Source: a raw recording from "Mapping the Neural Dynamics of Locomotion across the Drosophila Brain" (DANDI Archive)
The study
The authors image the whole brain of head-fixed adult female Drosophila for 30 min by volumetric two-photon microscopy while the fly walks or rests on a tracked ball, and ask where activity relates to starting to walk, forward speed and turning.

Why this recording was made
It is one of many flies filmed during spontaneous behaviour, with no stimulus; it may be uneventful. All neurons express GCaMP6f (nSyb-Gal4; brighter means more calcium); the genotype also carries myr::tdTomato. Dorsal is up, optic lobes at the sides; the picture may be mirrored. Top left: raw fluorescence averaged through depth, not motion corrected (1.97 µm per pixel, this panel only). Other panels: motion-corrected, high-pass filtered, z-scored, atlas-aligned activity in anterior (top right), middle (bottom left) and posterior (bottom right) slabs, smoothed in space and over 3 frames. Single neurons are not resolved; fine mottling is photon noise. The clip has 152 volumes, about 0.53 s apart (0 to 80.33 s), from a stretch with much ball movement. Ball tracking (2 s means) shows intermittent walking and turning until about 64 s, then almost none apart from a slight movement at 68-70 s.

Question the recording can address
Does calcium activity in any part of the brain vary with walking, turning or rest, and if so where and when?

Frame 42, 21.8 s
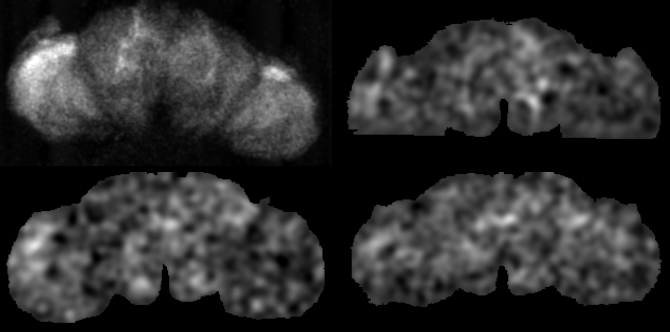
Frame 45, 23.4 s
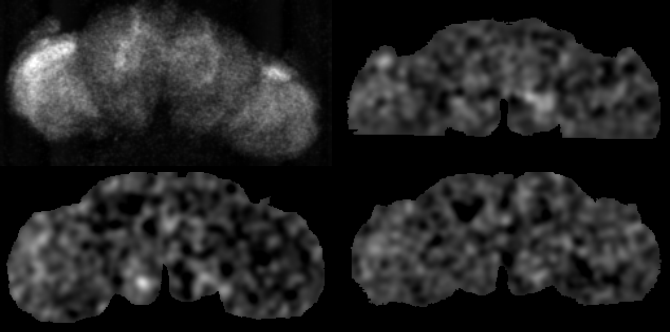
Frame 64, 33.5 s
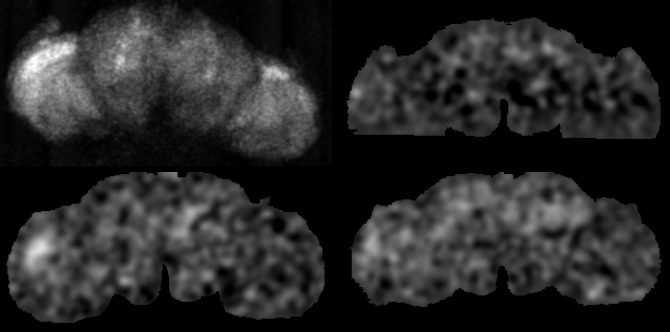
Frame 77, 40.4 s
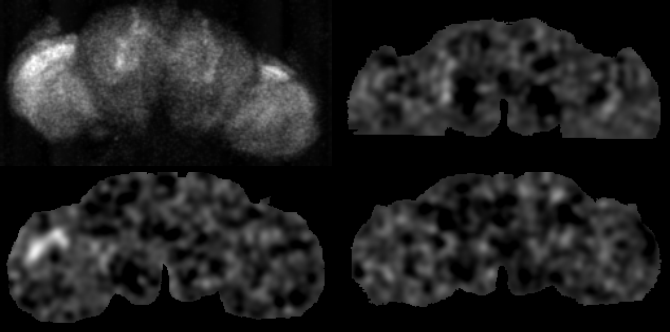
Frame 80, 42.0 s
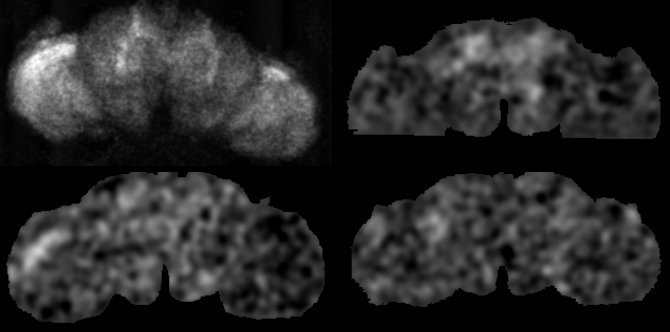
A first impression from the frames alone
One optic lobe joins walking-linked activity only partway through, although earlier bouts were as vigorous. Seen: in the 4-6 s, 8-10 s and 14-16 s bouts this lobe has no strong sustained patch, and a dark pocket lies at or near the same site at 10.6-11.2 s and 18.1-20.2 s. A first patch appears at 21.8-22.9 s. From about 29 s it is the strongest signal in the brain during most bouts, until about 64 s. Ball data: turning reached 88 degrees/s at 4-6 s, so walking alone does not switch it on. Inference: the coupling between locomotion and these optic-lobe neurons may have changed within the clip, for example through a state-dependent (octopaminergic) gain change, a change in what that eye sees, or slow tissue displacement bringing a bright layer into the voxel. It is one-sided, which argues against a purely global gain signal.

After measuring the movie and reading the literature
Walking-linked optic lobe patch brightens, coupling seen throughout
One side of this fly's visual brain follows walking from the start of the clip; partway through its resting level rises for about 35 seconds, so it only looks as if it joins in late.

The untested part first: without tdTomato or the full 30 min, the cause of the slow rise, and even its neural origin, cannot be settled here.

The first reader saw an optic-lobe patch that seemed to join walking-linked activity only partway through. The brightening is real. A curved band in one lobe, probably medulla, becomes the strongest slow signal in the middle slab between about 28 and 64 s and goes dark when the fly stops. It also appears in raw fluorescence, and persists among frames matched for in-plane shift: 0.010 versus 0.142 z, 0.992 versus 1.059 raw.

The central claim fails. The band rises at 4 of 4 onsets of turning before 28 s and 5 of 5 afterwards. Correlation with turning is 0.54 early and 0.56 late. Fast slopes do not differ detectably, 1.62 versus 2.11, nor with a region drawn from early data alone; an injected 75% loss would have shown. Raw GCaMP slopes are 0.00072 and 0.00059, close to the reader's own refutation test. The z slopes are nominally higher late, so a modest gain rise is not excluded. What clearly rises is the floor: -0.012 z in early pauses, +0.092 later, with nearly equal mean turning.

All 5 other flies show walking-linked activity at this atlas site, so it is an ordinary locomotor signal. None of their 10 sites has a step as large in z, but fly_101 has one as large relative to its own range, and a step improves the fit in fly_097 as much as here. One-sidedness is weak evidence: the other lobe lies lower and dimmer and may be poorly imaged or registered.

Could processing have made it? Z-scoring and display clipping exaggerate the contrast between early and late, since dark early dips are cut off, and an 80 s excerpt can make ordinary slow wandering look like a switch. They did not create the rise, which is in raw data. Depth averaging hides axial motion. Motion contributes: 33% of raw variance follows shifts, the rise shrinks when they are regressed out, and the uncorrected map has an edge dipole. A slow filter with changed gain fits as well as an added step.

The source abstract reports locomotor signals in about 40% of the brain; the paper was unavailable. The nearest opened paper, PMC10168698, already reports walking-linked optic-lobe activity. What is left is one slow, one-sided level change in 1 fly of 6. The useful next step is the 30 min recording with tdTomato.

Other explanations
1) Coupling switches on: against, 4 of 4 early onsets; under 5%. Modest gain rise (up to about 1.8-fold): nominally favoured by z slopes, opposed by raw slope, not significant; 25%.
2) Tissue or focus movement: for, dorsal-edge dipole in the uncorrected raw map, 33% of raw variance tied to shifts, rise shrinks when shifts are regressed out. Against, survives matching for in-plane shift, and is seen in a 36-plane average, which should blunt small axial shifts (inference). Axial shift and local deformation untested without tdTomato; 20% as main cause.
3) Slow integration of walking or arousal: mean turning equal in both periods; integrator alone fits less well (0.67), but a slow filter with changed gain fits 0.88, and walking before the clip is unknown; 25% as part.
4) Change in visual input to that eye: untested; 15%.
5) One-sidedness from imaging or registration of the other lobe: the mirror site follows turning in 5 of 5 other flies but not here (r 0.09); the right lobe sits lower and dimmer in the raw panel and has a separate drift not tied to walking (r -0.10); plausible, 50%.
These overlap and do not sum to one.

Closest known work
Nearest: PMC10168698 (opened, passages read): global walking activity in fly whole-brain imaging, optic-lobe components, an octopamine component linking optic lobe and periesophageal neuropil strongly correlated with walk; similar global pattern with eyes painted. Same: walking-linked optic lobe. Left as new: only a one-sided slow level change in 1 fly, not mentioned in the passages read.
PMC10495430 (opened, passages read): running-related neurons on two timescales, 31% with time constants over 20 s, and residual activity over seconds to minutes. Differs: dorsal third of central brain, not optic lobe.
PMC6395010 (opened, passages read): global increase in walking, also in a norpA fly; spontaneous discharges and slow waves in the medulla in some recordings, possibly light-driven. Differs: not tied to walking bouts or one lobe.
PMC3810598 (not opened, search abstract): octopamine and locomotion change fly visual responses. Differs: responses to visual motion, not baseline.

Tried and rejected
Coupling absent early (4 of 4 early onsets rise; slopes). More turning late (35.4 versus 36.1 deg/s). In-plane motion as sole cause (rise survives correction, a check, and shift matching). Walking filter with neither step nor gain change (0.67 versus 0.88). Circular mask (early-only mask gives similar slopes and floor rise). Not rejected: modest gain change, axial motion. The main site's mask came from the late-minus-early map, so its step is selection-favoured; other flies used that fixed mask.

